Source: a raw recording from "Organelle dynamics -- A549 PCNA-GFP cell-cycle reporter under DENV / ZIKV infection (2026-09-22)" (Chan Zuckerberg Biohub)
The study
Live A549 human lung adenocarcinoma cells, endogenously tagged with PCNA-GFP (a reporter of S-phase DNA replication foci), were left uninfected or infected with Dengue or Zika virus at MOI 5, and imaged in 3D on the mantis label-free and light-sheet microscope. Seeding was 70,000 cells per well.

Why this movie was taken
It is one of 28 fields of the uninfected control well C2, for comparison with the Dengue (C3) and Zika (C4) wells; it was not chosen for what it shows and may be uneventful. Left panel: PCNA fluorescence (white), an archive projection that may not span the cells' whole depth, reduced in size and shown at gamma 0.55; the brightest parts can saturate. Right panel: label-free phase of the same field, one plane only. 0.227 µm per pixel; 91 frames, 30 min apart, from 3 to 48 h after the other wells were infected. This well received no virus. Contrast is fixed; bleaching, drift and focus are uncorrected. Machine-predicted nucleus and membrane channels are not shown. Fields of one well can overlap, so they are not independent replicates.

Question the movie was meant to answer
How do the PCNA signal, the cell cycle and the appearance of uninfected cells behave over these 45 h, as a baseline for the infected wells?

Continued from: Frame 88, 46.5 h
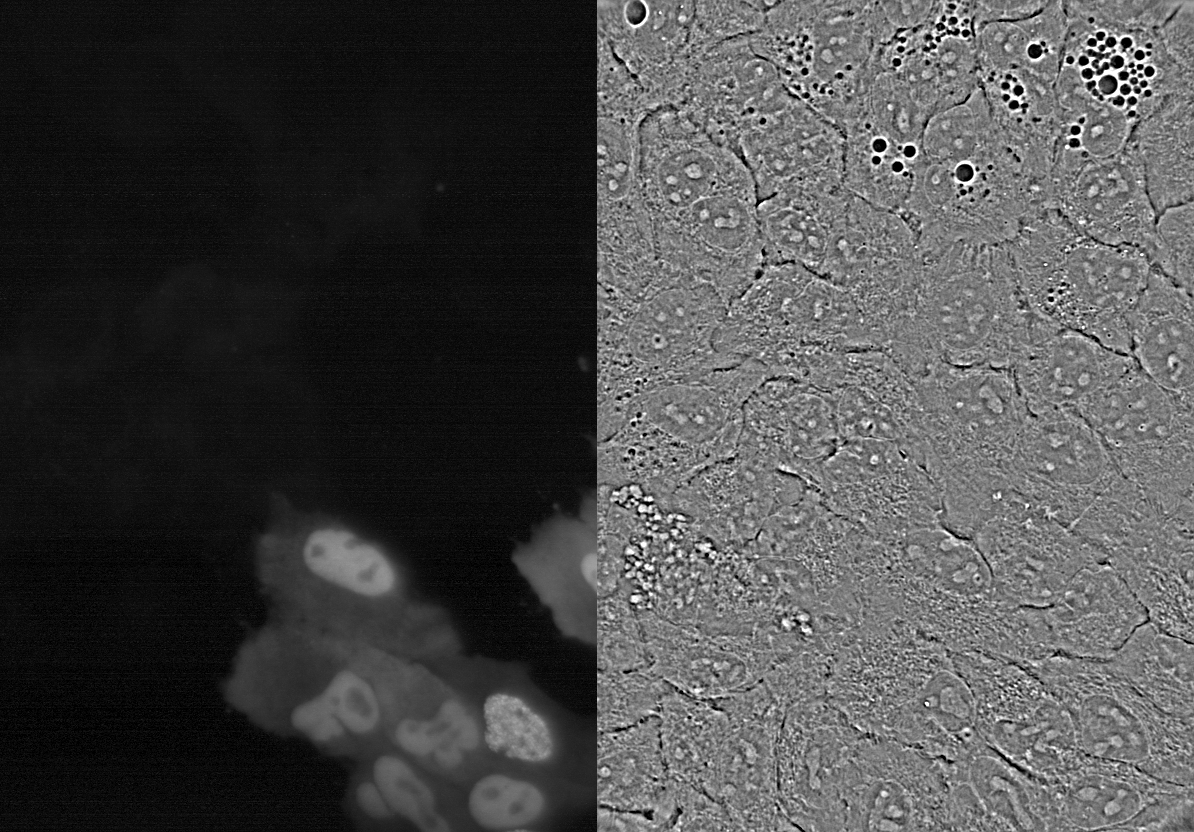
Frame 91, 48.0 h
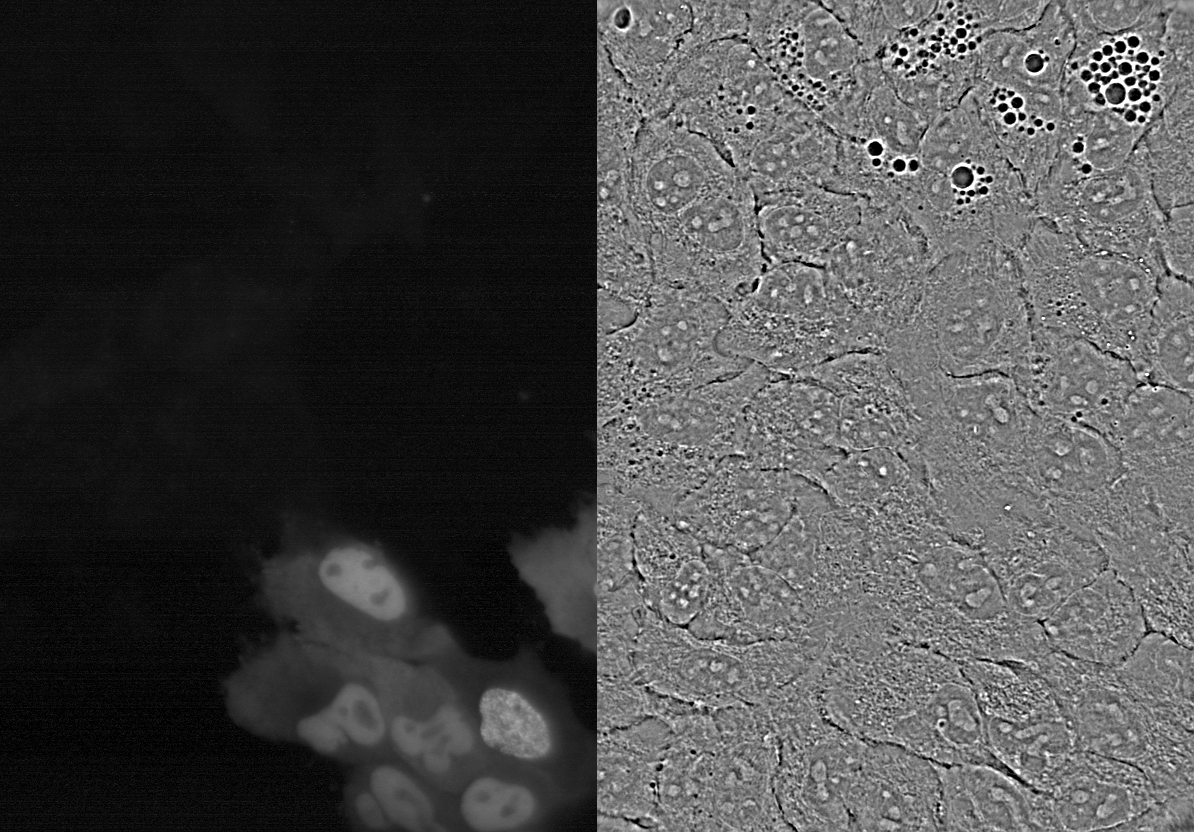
The baseline ends with the layer confluent and still cycling. The oval nucleus stays in S phase, now at least 5 h after foci appeared. PCNA remains densely granular around dark nucleoli, with a brighter rim along one side by 48.0 h, perhaps a first move toward mid S, but no large late foci. The other smooth nuclei in view still do not replicate, including the oval nucleus's sister about 15.5 h after their division, so the lobed nuclei's long G1 or arrest continues to the end.

On the left, strong blebbing persists to 47.0 h and is almost gone by 47.5 h, when flat neighbouring cells with visible nucleoli occupy the site. The actin cortex probably reattached to the membrane and drew the blebs in, as in re-spreading after mitosis. This strengthens the mitotic-exit reading and argues against death. No new rounding is clear.

The vacuole-like inclusions keep growing without visible cell loss, so vacuolation or transient blebbing alone would not indicate infection. With few labelled cells, these cycle times are only a rough baseline.

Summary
PCNA clamps load onto DNA at replication sites and come off when copying ends, so the reporter shows S phase as nuclear foci; at envelope breakdown it fills the rounded cell. The lobed nucleus passed from fine granules (3.0 h) to large late-S clusters (13.5 h), then divided at 16.0 h. Its elongated neighbour finished S phase by 17.0 h and divided at 21.0-22.0 h. Two smooth nuclei, possible sisters, began replicating near 15.5 and 19.0 h; the first left the field, and the second was still replicating at 38.5 h. A separate bottom-edge nucleus, in S phase from about 14.0 h, divided by 32.5 h, and one of its daughters entered S phase by 43.0 h. The right-edge cell gave the one complete sequence from S-phase entry to mitosis: entry by 23.5 h, exit by 36.5 h, envelope breakdown by 39.5 h. Meanwhile cells migrated, rounded on retraction fibres, divided (from 3.5 h), blebbed and re-spread, closing the last large gap by 28.5 h. Division continued in the confluent layer to at least 45.5 h.

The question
This movie answers it partly. Uninfected cells keep cycling: PCNA moves from fine to coarse foci, clears, then disperses at mitosis (3.0, 13.5, 15.5-16.0 h; right-edge cell, 23.5-40.0 h). S phase took about 13 h in the one complete case, with others lasting at least 14.5 and 19.5 h; G2 took about 1-4 h, and the one G1 timed from division to S phase 10-10.5 h. The patch becomes confluent, and I saw no clear death. Blebbing after division and late vacuoles occur without virus. Few bright cells, edge losses and uncorrected bleaching prevent reliable population rates. The faint glow of other cells is not nuclear enough to read their cycle. One uninfected field cannot show what infection changes.

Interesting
1. Some daughter nuclei, several lobed and one with a separate small nuclear body, stay smooth for 26-32 h after division, while a daughter born at 32.5 h replicated within 10.5 h. Prolonged G1 or arrest after faulty segregation, replication damage or light damage could explain this. In RPE-1 cells, damage from the mother's S phase can arrest daughters through p21 (PMC5364389). I am sure of the absent foci, unsure of the cause. Test with chromatin and lamin imaging, a CDK2 activity reporter, p21 staining and lower light doses.

2. Cytoplasmic PCNA rises at each of the four labelled divisions and falls only slowly; in one daughter the nucleus-to-cytoplasm ratio climbs from about 1.5 to 4 over 26 h, against 5-11 in most cells before division. It does not block replication, because the daughter replicating from 43.0 h still had it. Slow import, a leaky envelope or cleaved GFP could explain it. Test with a nuclear-import reporter, PCNA antibody staining and a western blot for free GFP.

3. Spherical inclusions enlarge and multiply in crowded cells toward the top, their imaged area rising about fivefold from 43.0 to 48.0 h. They could reflect endolysosomal swelling, nutrient stress or lipid storage. I am sure they accumulate; one phase plane leaves vacuole versus droplet uncertain. Test with BODIPY, LysoTracker and dextran uptake, with and without fresh medium and at different densities.

